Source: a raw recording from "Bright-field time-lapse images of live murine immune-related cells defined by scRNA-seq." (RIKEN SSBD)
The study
The depositors filmed single live mouse cells in bright field, then isolated each with an automated cell picker and profiled it by single-cell RNA sequencing, which gave the cell its type. One set covers three cell lines (T cell, leukemia, hematopoietic progenitor); the other covers primary blood CD4+ T, CD8+ T and B cells.

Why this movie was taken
It is one of many recordings in a collection pairing each cell's label-free images with its sequencing-defined type; it was not chosen for any event. It shows one cell assigned to the T cell line; the lines were apparently imaged as a mixture (inferred from the file name). Greyscale transmitted light, Nikon Ti2-E, 20x objective, one focal plane; there is no fluorescent marker, and brightness is optical contrast that depends on focus. 30 frames, 1 min apart, 0 to 29 min. The field is a 32 x 32 µm crop, enlarged 4x (bicubic) to 0.08 µm per pixel, so true sampling is 0.32 µm. The crop appears re-centred on the cell in each frame, so travel across the dish cannot be read. Contrast is fixed; no frames were dropped or averaged. No treatment is recorded; medium, temperature and substrate are unknown.

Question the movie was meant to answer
What do the outline, size and internal bright-field texture of this cell look like, and do they change over 29 min?

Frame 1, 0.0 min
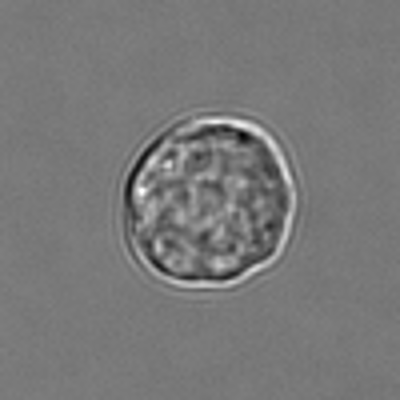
This is a single mouse T-lineage cell from a culture line, identified afterwards by its transcriptome. A lymphocyte of this kind is a large nucleus wrapped in a thin layer of cytoplasm holding mitochondria, vesicles and ribosomes. Its plasma membrane is held in shape by a contractile actomyosin cortex, which keeps the cell round when it is unattached and drives ruffles, blebs or a leading edge when locally remodelled. With no treatment recorded, the movie probes this resting behaviour: whether outline, size and internal texture hold steady or shift over half an hour.

The cell is now nearly round and about 13 µm across, larger than a typical resting blood T cell (roughly 6–8 µm in other work) and in keeping with a growing, cycling line. It shows no uropod, lamellipodium or cleavage furrow, so it is neither clearly polarised nor dividing. Its margin is slightly flattened or indented on the lower right and upper left, which hints at uneven cortical tension. The sharp, continuous edge and lack of large blebs suggest an intact membrane. The mottled interior probably mixes organelles with nuclear texture, but no nuclear boundary can be traced in this single plane. The small, highly refractile spots near the upper-left cortex may be vesicles or lipid droplets.

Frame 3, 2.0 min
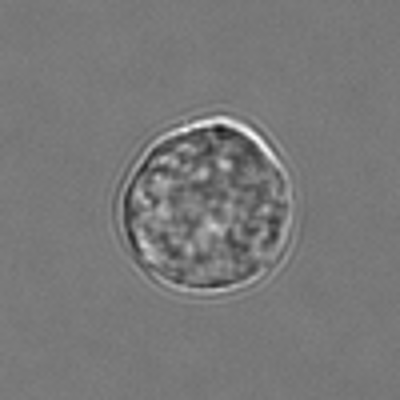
The cell is actively remodelling its cortex while staying about 13 µm across. The shallow indentation seen at the start has filled out, and within the last minute the opposite side has drawn into a blunt corner with straighter flanks. A rounded, unattached cell under even tension would stay smooth, so the actomyosin network is probably tightening and relaxing in patches, or actin is pushing weakly at the corner. The cell could also have rolled, bringing an existing ridge into profile. One corner does not amount to a leading edge, and no uropod has formed.

Inside, the refractile granules clustered near one flank at 1 min are more scattered by 2 min, and few can be matched from frame to frame. Organelles are probably being jostled and carried along microtubules, although rotation or a slight focus shift would also reshuffle the texture. The unbroken margin and steady size give no sign of swelling, shrinkage or lysis.

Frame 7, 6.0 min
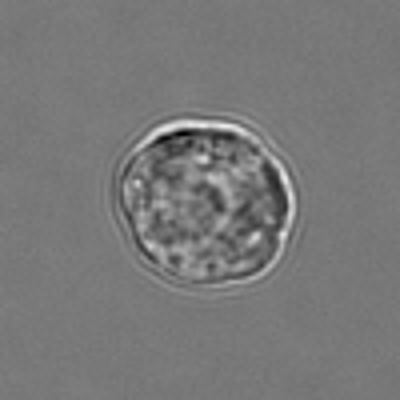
The cell's cortex has become more restless, raising broad, shallow lobes separated by small notches at several places around the cell. The blunt corner seen at 2 min persists as a bulge through 5 min, then broadens into a smooth cap. Meanwhile, a notch opens on the opposite side at 3 min, the outline is most lobed at 4 min, and by 6 min a dent marks a different flank. Such changes suggest patches of actomyosin weakening and re-tightening, letting cytoplasmic pressure push the membrane out as low blebs; actin-driven ruffling is also possible. Multiple, changing dents make a single ridge rolling into view less likely, though rotation may contribute. One-minute sampling cannot show whether any lobe travels around the cell.

The cell remains about 13–14 µm across with an intact margin, so this looks like local reshaping rather than swelling or spreading. No lobe has become a stable leading edge. The very dark spot near the cortex at 4 min is gone a minute later, probably having moved out of focus.

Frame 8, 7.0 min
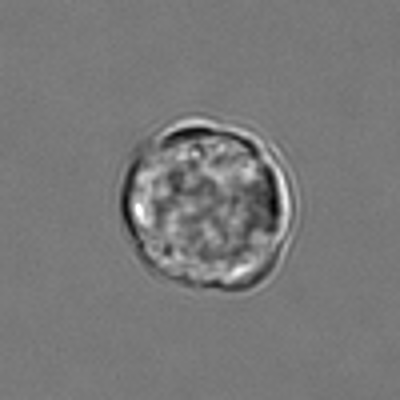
The cell's cortex is again breaking into separate lobes: within one minute the smooth cap seen at 6 min has narrowed into a small dome with a notch on either side. A second shallow lobe bulges next to it, and a third rounds out farther along the same flank. The dome looks free of granules, as expected of a low bleb where membrane bulges over a weakened cortex and fills with cytosol, although its dark crescent may be partly edge optics, and an actin ruffle remains possible. Re-tightening of the cortex at the notches would explain how one broad cap became narrower bulges.

Just beside the dome the margin fades, probably because the membrane there tilts out of focus; no content spills out and the cell stays about 13–14 µm across, arguing against rupture. Refractile bodies now lie close to the cortex on two sides. If they are the same bodies as before, their shifts do not fit one simple in-plane rotation, so internal movement or tumbling probably contributes.

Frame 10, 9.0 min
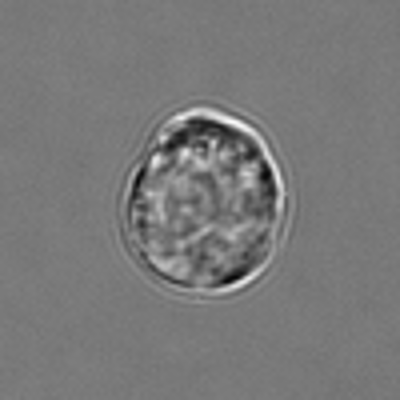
The cell is concentrating its protrusion on one side and becoming slightly egg-shaped. By 8 min the separate dome and its neighbouring lobe have merged into a broad cap. By 9 min this cap has pushed out to a blunt peak, with a shoulder notch on one flank, and the cell measures roughly 14.5 by 12.5 µm. The opposite margin, still dented at 8 min, is now smooth. The same side has bulged since 6 min, longer than a single bleb should last: in Arp3-depleted cytotoxic T cells, blebs expand in about 19 s and retract in about 32 s (PMC7028084). Repeated blebs from a persistently weaker cortex, or actin pushing outward, would fit better, while tension rounds the rest. This could be early polarisation, but there is no uropod, and tumbling could also present a longer profile.

Most granules lie behind a relatively clear zone under the peak, consistent with cytosol or an actin-rich layer filling the bulge first. Faint arcs and streaks deeper inside might mark a nuclear edge or fold, but the altered rim contrast points to a focus or tilt change that could have brought them into view. The narrowing offsets the lengthening, so swelling is unlikely.

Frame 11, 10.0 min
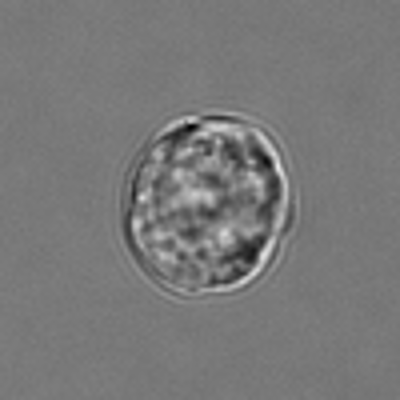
The cell is withdrawing its blunt peak and rounding up again, to roughly 14 by 13 µm, so the egg shape at 9 min did not develop into stable polarity. Actomyosin probably reassembled beneath the bulging membrane and pulled it back, as in bleb retraction in other cells. The shoulder notch has also smoothed out, and much of the clear zone under the peak has been replaced by granular texture, as expected if cytosol drained back and organelles moved in. However, the rim at the former peak has reversed contrast, so the membrane there may partly have tilted out of focus. A faint, low bulge now flanks the cell on one side, suggesting that the cortex is yielding elsewhere.

The arcs and streaks seen at 9 min are gone, which weakens their reading as a nuclear edge or fold. A small ring-like body near the former peak seems to keep its place, arguing against a large rotation if it is the same one. The margin remains intact.

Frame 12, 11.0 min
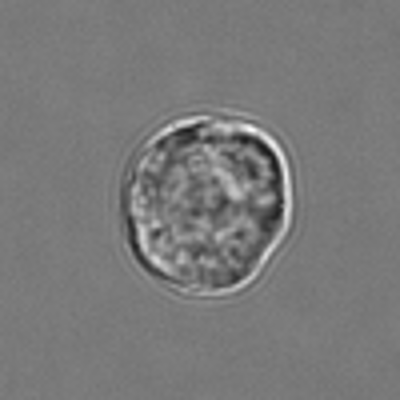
The cell has moved its bulging to a neighbouring flank. The faint, low bulge of 10 min has become a broad, smooth lobe, bordered below by a newly straightened, slightly indented stretch of margin. Cytoplasmic pressure probably pushed the membrane out where the cortex yielded, while actomyosin held or tightened beside it. At 10 min a faint contour lay outside the main rim there; now one continuous rim follows the lobe. That would fit a bleb whose cortex has reassembled beneath the membrane, but also a bulge rolling into focus.

The former peak has regained a bright rim, supporting the earlier suspicion that tilt or focus caused its reversed contrast. Reversed contrast now marks the opposite lower flank, so the cell may have tipped. The interior looks finer-grained, and a rod-like body about 3 µm long has appeared, possibly a mitochondrion or nuclear fold newly in focus. The cell stays roughly 14 by 13 µm with an intact margin, so it is being reshaped without clear swelling.

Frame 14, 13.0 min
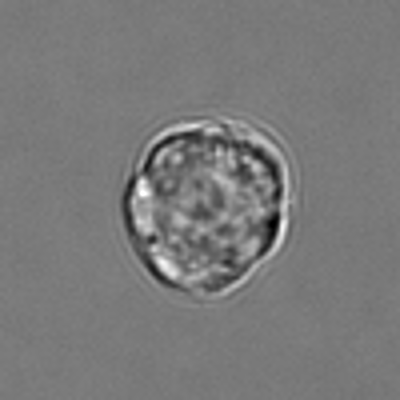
The cell briefly becomes angular, then rounds up while forming new low lobes, so its cortex is still yielding and recovering in patches within about a minute. At 12 min the broad lobe is split by a small notch, one flank is straight and the lower end narrows to a blunt point. By 13 min that point has shortened, and a shallow lobe bounded by a sharp notch stands on the opposite flank. Smooth, granule-poor strips line that side, and a thin clear cap lies outside a dark inner contour at the upper right. Both fit blebs in which membrane has lifted and cytosol filled the gap, though an actin ruffle or edge optics could look similar.

A dark-centred body near the lower-left cortex, perhaps a vesicle, and a fainter streak where the rod lay keep roughly their places. If they are the same structures, large rotation is unlikely, which favours true local reshaping. The cell remains about 14 by 13 µm and intact, with no stable front.

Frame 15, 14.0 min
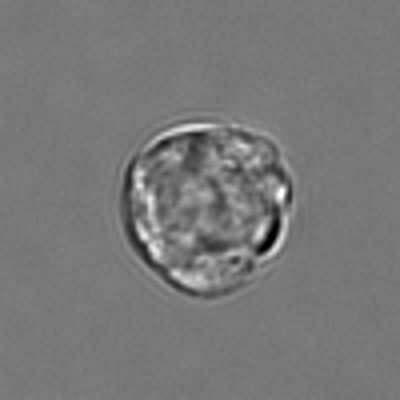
The cell has moved its bulging again, now to the right flank and lower end, without changing size (about 13.5 by 14 µm). The sharp notch on the left has smoothed into a continuous curve. On the right, the nearly straight margin of 13 min has broken into two or three low lobes with small notches between them, so the cortex is probably recovering in one patch while yielding in another. The clear cap at the upper right has lost its dark inner contour and now holds granular texture, as expected if organelles entered a bleb once its old cortex dispersed, though a focus change could also erase that contour.

Granules now lie mostly at the lower end and upper right, around a smoother central region with a dark band along its lower side. This could be the nucleus with cytoplasm gathered at its edges, but no complete boundary is visible. A central dark streak seems to persist, whereas the ring-like and dark-centred bodies have gone, so some tumbling cannot be excluded.

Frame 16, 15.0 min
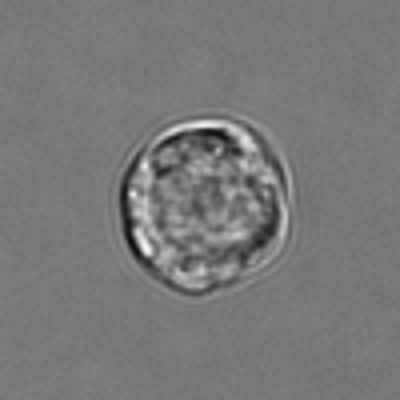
The cell has smoothed its right flank within a minute. The two or three low lobes and their notches have merged into one broad curve, with only a slight crease where two stretches of rim overlap. Actomyosin has probably re-tightened under those lobes, or neighbouring blebs have fused. At the lower right, a thin, pale, granule-poor crescent now lies outside a dark inner contour. This resembles the clear cap at 13 min and fits membrane newly lifted from its cortex, though a fold or tilted edge could look similar. The margin beside it is slightly flattened toward the blunt lower end.

Bright granules still line the left cortex, so a large in-plane rotation is unlikely. They lie outside a more evenly mottled central region, which strengthens the idea of a large nucleus with a thin cytoplasmic layer, although its boundary remains incomplete. The dark band below the centre has broken up, so it was probably not a fixed nuclear edge. The cell remains about 13.5 by 14 µm and intact.

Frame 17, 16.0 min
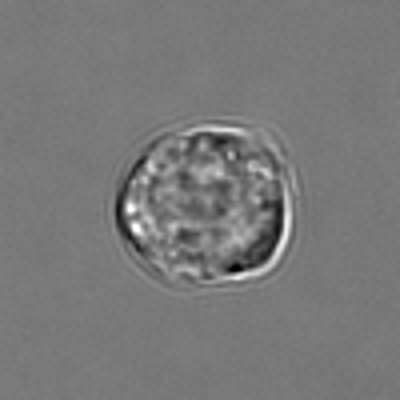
The cell has pulled in its blunt lower end and shifted its bulging to two flanks, so it is now wider than tall, about 14.5 by 12.5 µm. The lower margin has flattened. The lower-right flank, slightly flattened a minute ago with a pale crescent outside a dark contour, has filled into a broad, rounded shoulder with one continuous rim. This fits a bleb whose cortex has re-formed beneath the membrane while actomyosin drew in the lower end and displaced cytoplasm sideways, though tilt or focus could also merge those contours. The left flank has become a blunt corner.

The cell has probably also turned a little clockwise: the interior texture matches best after a turn of about 8°, and a small bright body near the top shifts the same way. Two bright granules lie just inside the left corner. If they are the spot and elongated body seen there before, they have drawn together from opposite directions, which a turn alone cannot do, suggesting organelles carried by cortical deformation. The slightly smaller profile could reflect tumbling or a dimmer rim rather than volume loss; the margin shows no rupture.

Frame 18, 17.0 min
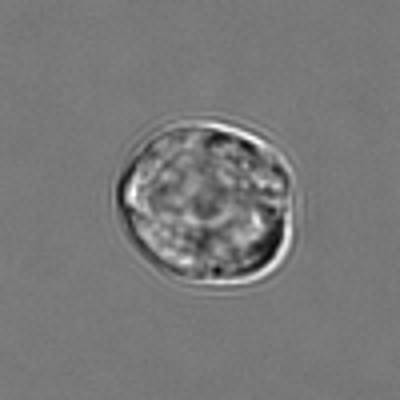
The cell has probably turned slightly clockwise in the image plane, by roughly 10–15°, carrying much of its outline with it. The granules at the left corner appear to have shifted upward, the upper-right cluster downward and a dark cortical spot along the lower margin to the left. The flattened top has tilted, and the crease on the right has moved down. If these matches are right, rolling of a loosely attached cell explains part of this minute's change, so not every shifted lobe reflects fresh cortical remodelling.

Some reshaping is still local. The left corner has become a small cap with a new notch below it, and its two bright granules now appear as one elongated body, perhaps squeezed together or blurred by focus. On the right, fine streaks converge on the crease, probably a membrane fold between two bulges. A pale arc about 4 µm long below the centre might be a nuclear fold. Size holds at about 14 by 13 µm, and the margin is intact.

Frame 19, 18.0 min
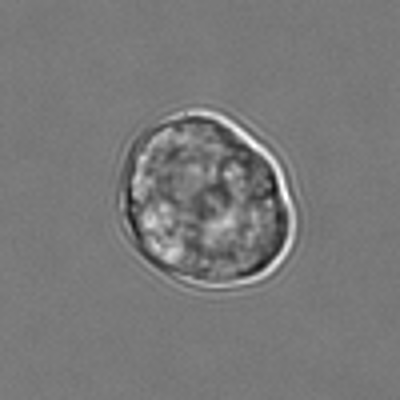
The cell has drawn in its left corner and flattened its upper-right flank, so it is now slightly elongated along an oblique axis, about 15 by 13 µm. The corner's notch has gone, leaving a smoothly curved margin, as expected if actomyosin re-tightened there. The crease between the right-hand bulges has softened into a shallow indentation.

Further clockwise rolling probably contributes, by less than 10°: the straight upper margin is steeper, and the bright granules at the lower left seem to have shifted slightly along the cortex. However, the right-hand indentation has not moved down with them, so rigid rotation alone does not explain the change.

The elongated body at the former corner has given way to a thin, bright cortical line, while pale granules gather just below. Organelles may have spread out as the corner relaxed, or a tilt exposed others. The pale arc below the centre has become a diffuse patch, weakening its reading as a nuclear fold, although the dark area above it persists. The margin remains intact, without clear swelling.

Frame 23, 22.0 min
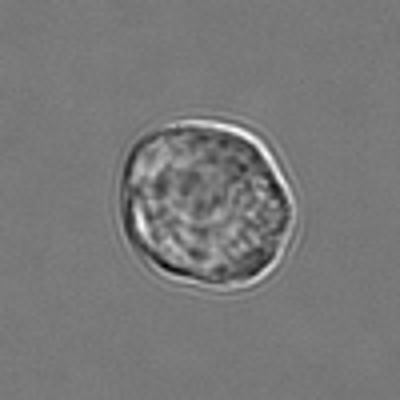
The cell tightens an existing crease into a notch, then releases it within about a minute. The shallow right-hand indentation of 18 min is sharpest at 19 min, with a dark line running inward from it. By 20 min that flank is convex again and the cell is still slightly elongated along its oblique axis. Actomyosin probably constricted between two bulges before relaxing, or cytoplasm refilled the gap. The earlier clockwise turn has stopped: from 19 to 21 min the interior texture turns at most a few degrees per minute, and counterclockwise. Rolling in the plane therefore does not explain the notch, although tilting could deepen or hide a fold.

Bright and dark granules remain near the former notch at 20 and 21 min, so organelles may have gathered there. By 22 min they give way to finer texture, and the flank has become a blunt corner. A shallow dent at the top at 21 min has also smoothed out, so remodelling remains local and short-lived.

Curved bands around the centre at 22 min might outline part of the nucleus, but a focus change could produce similar arcs. The cell measures about 14.5 by 13 µm and is intact, without stable polarity.

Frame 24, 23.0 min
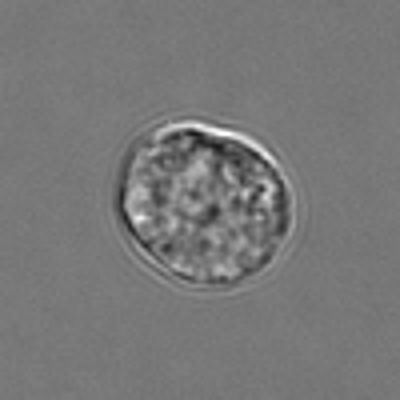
The cell has rounded off its right-hand corner and raised a small, low dome at the upper left, so cortical yielding has moved to another flank while the profile stays about 14 by 13 µm. A shallow dent separates the dome from the upper-right margin, and its other end stops at a small step where the bright rim breaks off. Membrane probably bulged there while neighbouring actomyosin held or tightened, although a fold tipped into view could look similar. The dome contains dark and granular texture rather than a clear cap, so it does not look like a freshly lifted, cytosol-filled bleb.

The curved bands around the centre have given way to coarser mottling with a dark central spot, which weakens their reading as a nuclear outline. The bright cortical line on the left is now a compact spot in roughly the same place, perhaps the same organelle seen at another tilt or focus. The lower-left margin has straightened, and nothing suggests rupture.

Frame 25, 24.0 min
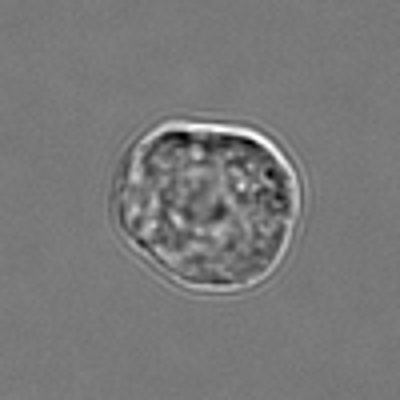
The cell has probably rocked slightly counterclockwise, by roughly 10–15°, while smoothing its outline. The low dome seems to have become the blunt upper-left corner, the sloping margin beside it now lies almost flat, and a dark granule near the right cortex appears to have moved upward. This is opposite to the turn suggested at 17 min, so a loosely held cell is more likely wobbling than rolling steadily.

Rotation alone does not account for the dent beside the dome filling in: actomyosin probably re-tightened under the dome, or cytoplasm refilled the dent. Meanwhile, the lower-left margin has flattened further, perhaps under local contraction. The step in the upper-left rim has gone, but the rim has also brightened along the right, so tilt or focus contributes.

The central dark spot persists, now within a smoother area bordered by granules, possibly the nucleus, though no complete envelope is visible. The cell remains about 14 by 13 µm and intact.

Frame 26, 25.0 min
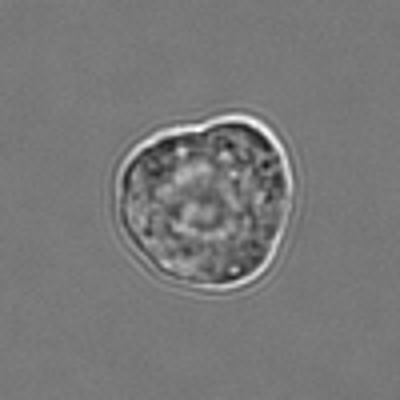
The cell is bulging at its upper right while continuing the counterclockwise turn suggested at 24 min. The bright granule below the top margin and the dark granule near the right cortex both appear to have shifted counterclockwise, by roughly 5–15°. The flat upper margin now slopes toward the left, as a turning cell would carry it. Rotation alone does not produce the new notch at its end, where the former smooth shoulder has become a rounded lobe. Probably the cortex yielded there while actomyosin held or tightened at the notch. The lobe holds granules, so organelles fill it as well as cytosol, and it looks less like a freshly lifted clear bleb.

The left rim is crisp again, so some tilt or focus change also contributes. The central dark spot has given way to a pale patch underlined by a dark arc and partly ringed by bright ones. This may be nuclear texture, such as a fold or the edge of a nucleolus, but it does not outline a whole nucleus. The cell measures about 14 by 14 µm, without clear swelling or rupture.

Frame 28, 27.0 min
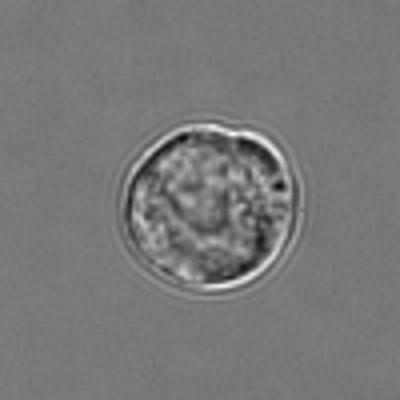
The cell partly reverses its recent turn while evening out its cortex. The top notch, the dark granule near the right cortex and, at 26 min, probably the bright granule near the lower margin all shift clockwise, and the notch and dark granule end up about 15–20° from their 25 min positions. This supports wobbling in a loosely held cell rather than steady rolling.

Rotation alone does not explain the reshaping. By 26 min the sloping margin left of the notch has swelled into a second lobe, deepening the notch. By 27 min both lobes have subsided into a rounder outline, about 13.5 µm across. Actomyosin probably held the notch while cytoplasm shifted between lobes, then tension evened out. A pale strip beneath the right margin could be a low bleb, but the altered rim contrast there also fits tilt.

The dark arc below the centre persists from 25 min and is now a U about 5 µm wide. It could be a nuclear fold or the border of a nucleolus, and is too small for a whole nucleus.

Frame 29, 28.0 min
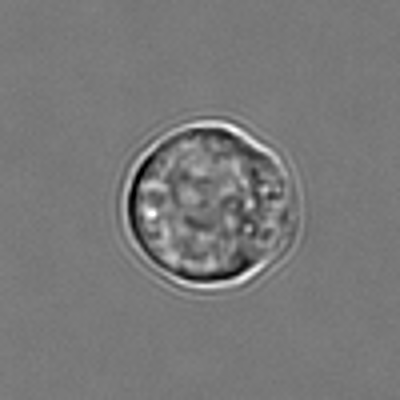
The cell is gathering a granule-rich bulge on its right flank while the rest of its margin becomes smoother. A shallow indentation at the upper right and a straightened lower-right margin now frame a broad cap. The cortex probably yielded there while actomyosin held on either side. Several bright and dark granules crowd the cap, so it is not a freshly lifted, clear bleb. Its dim rim suggests that part of it tilts out of focus.

The cell keeps turning in the direction seen since 26 min: the notch has moved about 20–25° clockwise, and the interior texture as a whole matches best after a clockwise turn of about 18°, although few single granules can be matched confidently. The notch also became shallower, which turning alone does not explain.

The smoother area left of the cap could be the nucleus, with organelle-rich cytoplasm to one side, though no envelope is visible. The U has shrunk to a bar about 2 µm long, weakening its reading as a stable nuclear fold. The cell remains about 13.5 by 13 µm, without visible rupture or an established uropod.

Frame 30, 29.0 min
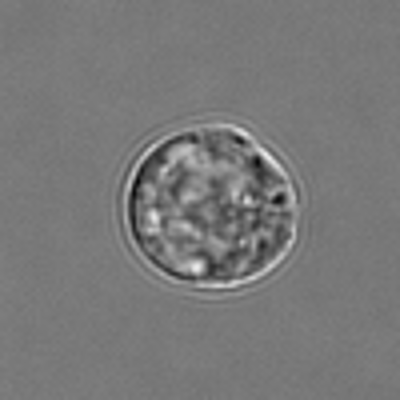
The cell is absorbing its right-hand cap into a more even outline: the straightened lower-right margin has rounded out and the dim rim there is crisp again. Actomyosin probably relaxed beside the cap or re-tightened over it, though the sharper rim also fits a small tilt. At the upper right, the broad indentation is now a small notch beside a straight stretch of margin, probably still under tension or folded.

The notch, the bright granule near the left cortex and probably a dark body near the right cortex keep roughly their places, so the clockwise turn has paused. The cap's granules are less crowded, perhaps spreading as it subsided. The central bar has gone, further weakening its reading as a nuclear fold.

At about 13.5 by 13 µm, the cell ends close to its starting size, with no visible rupture. Over 29 min its outline and texture changed repeatedly, but it showed no stable polarity, division or clear net swelling or shrinkage.

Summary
This single T-lineage cell behaves like a living, loosely held lymphocyte. A contractile actomyosin cortex probably holds it round, while cytoplasmic pressure pushes the membrane out wherever that cortex yields. This is inferred from shape, since nothing is labelled. The cell started nearly round, about 13 µm across (0 min), then raised shallow lobes and notches (3–7 min). Its bulging gathered into one blunt peak at 9 min, when it measured about 14.5 by 12.5 µm, but the peak was largely withdrawn by 10 min. New bulges followed on other flanks: a broad lobe (11 min), an angular outline (12 min), a left corner and lower-right shoulder (16 min), a sharp right-hand notch (19 min), paired upper lobes (26 min) and a granule-rich cap (28 min). It was probably elongated again, along other axes, around 16–20 min. From 16 min it probably also rocked in both directions. By 29 min it was rounder again, about 13.5 by 13 µm, with no visible division, stable front or rupture.

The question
The movie answers this partly. Outline is answered best: the cell is round to slightly angular or oval, with low lobes and notches that often change within a minute (compare 0, 9, 10, 16, 23 and 29 min). Size shows no clear net change: its longest diameter is mostly 14–15 µm and its shortest 12.5–14 µm, and its projected area varies by only about 3% around the mean, although one plane cannot measure volume. Texture is mottled, with small bright and dark granules often near the cortex, and little of the pattern survives one minute (median correlation about 0.3). This is not simply imaging noise: a leukemia-line cell recorded in the same way kept both its outline and its texture almost fixed for 29 min (correlation 0.99). How much of the change is organelle movement is unresolved, because tumbling and tilt also alter the pattern, as the rim's reversed contrast at 10 min warns. No complete nuclear boundary is visible. One cell cannot define its type; three other T-line cells and a progenitor cell also reshaped, so restlessness alone does not mark a T cell.

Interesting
1. Repeated low bulges without lasting polarity. Clear zones at 9, 13 and 15 min resemble blebs, so the cell may be testing protrusions without adhesion to stabilise one. I am confident of the reshaping, but only moderately of blebbing over ruffling. In cytotoxic T cells, blebs appeared after Arp3 depletion but not in control cells, measured about 3 µm, and expanded and retracted in about 19 and 32 s (PMC7028084). Many bulges here look broader, and blebs that brief could come and go between frames. Membrane and F-actin reporters filmed every few seconds, with myosin inhibition and an adhesive substrate such as ICAM-1, would test this.

2. Wobbling rather than steady rolling. Landmarks or whole texture seem to turn clockwise (16–18 min), slightly back (19–21 min), counterclockwise (24–25 min) and clockwise again (26–28 min), usually by about 5–20° per minute. A weak tether, medium flow or the cell's own shape changes could cause this. Confidence is moderate for the turns and low for the cause. Fast 3D imaging of a labelled nucleus, beside fixed cells in the same dish, would separate these causes.

3. Granules gathering near corners and bulges. Bright granules sit at the left corner at 16 min and crowd the right-hand cap at 28 min. Organelles may be carried by cortical deformation or held beside an off-centre nucleus. Confidence is low. Mitochondrial, lysosomal and lipid-droplet dyes with a nuclear stain would identify them, and microtubule disruption would test transport.

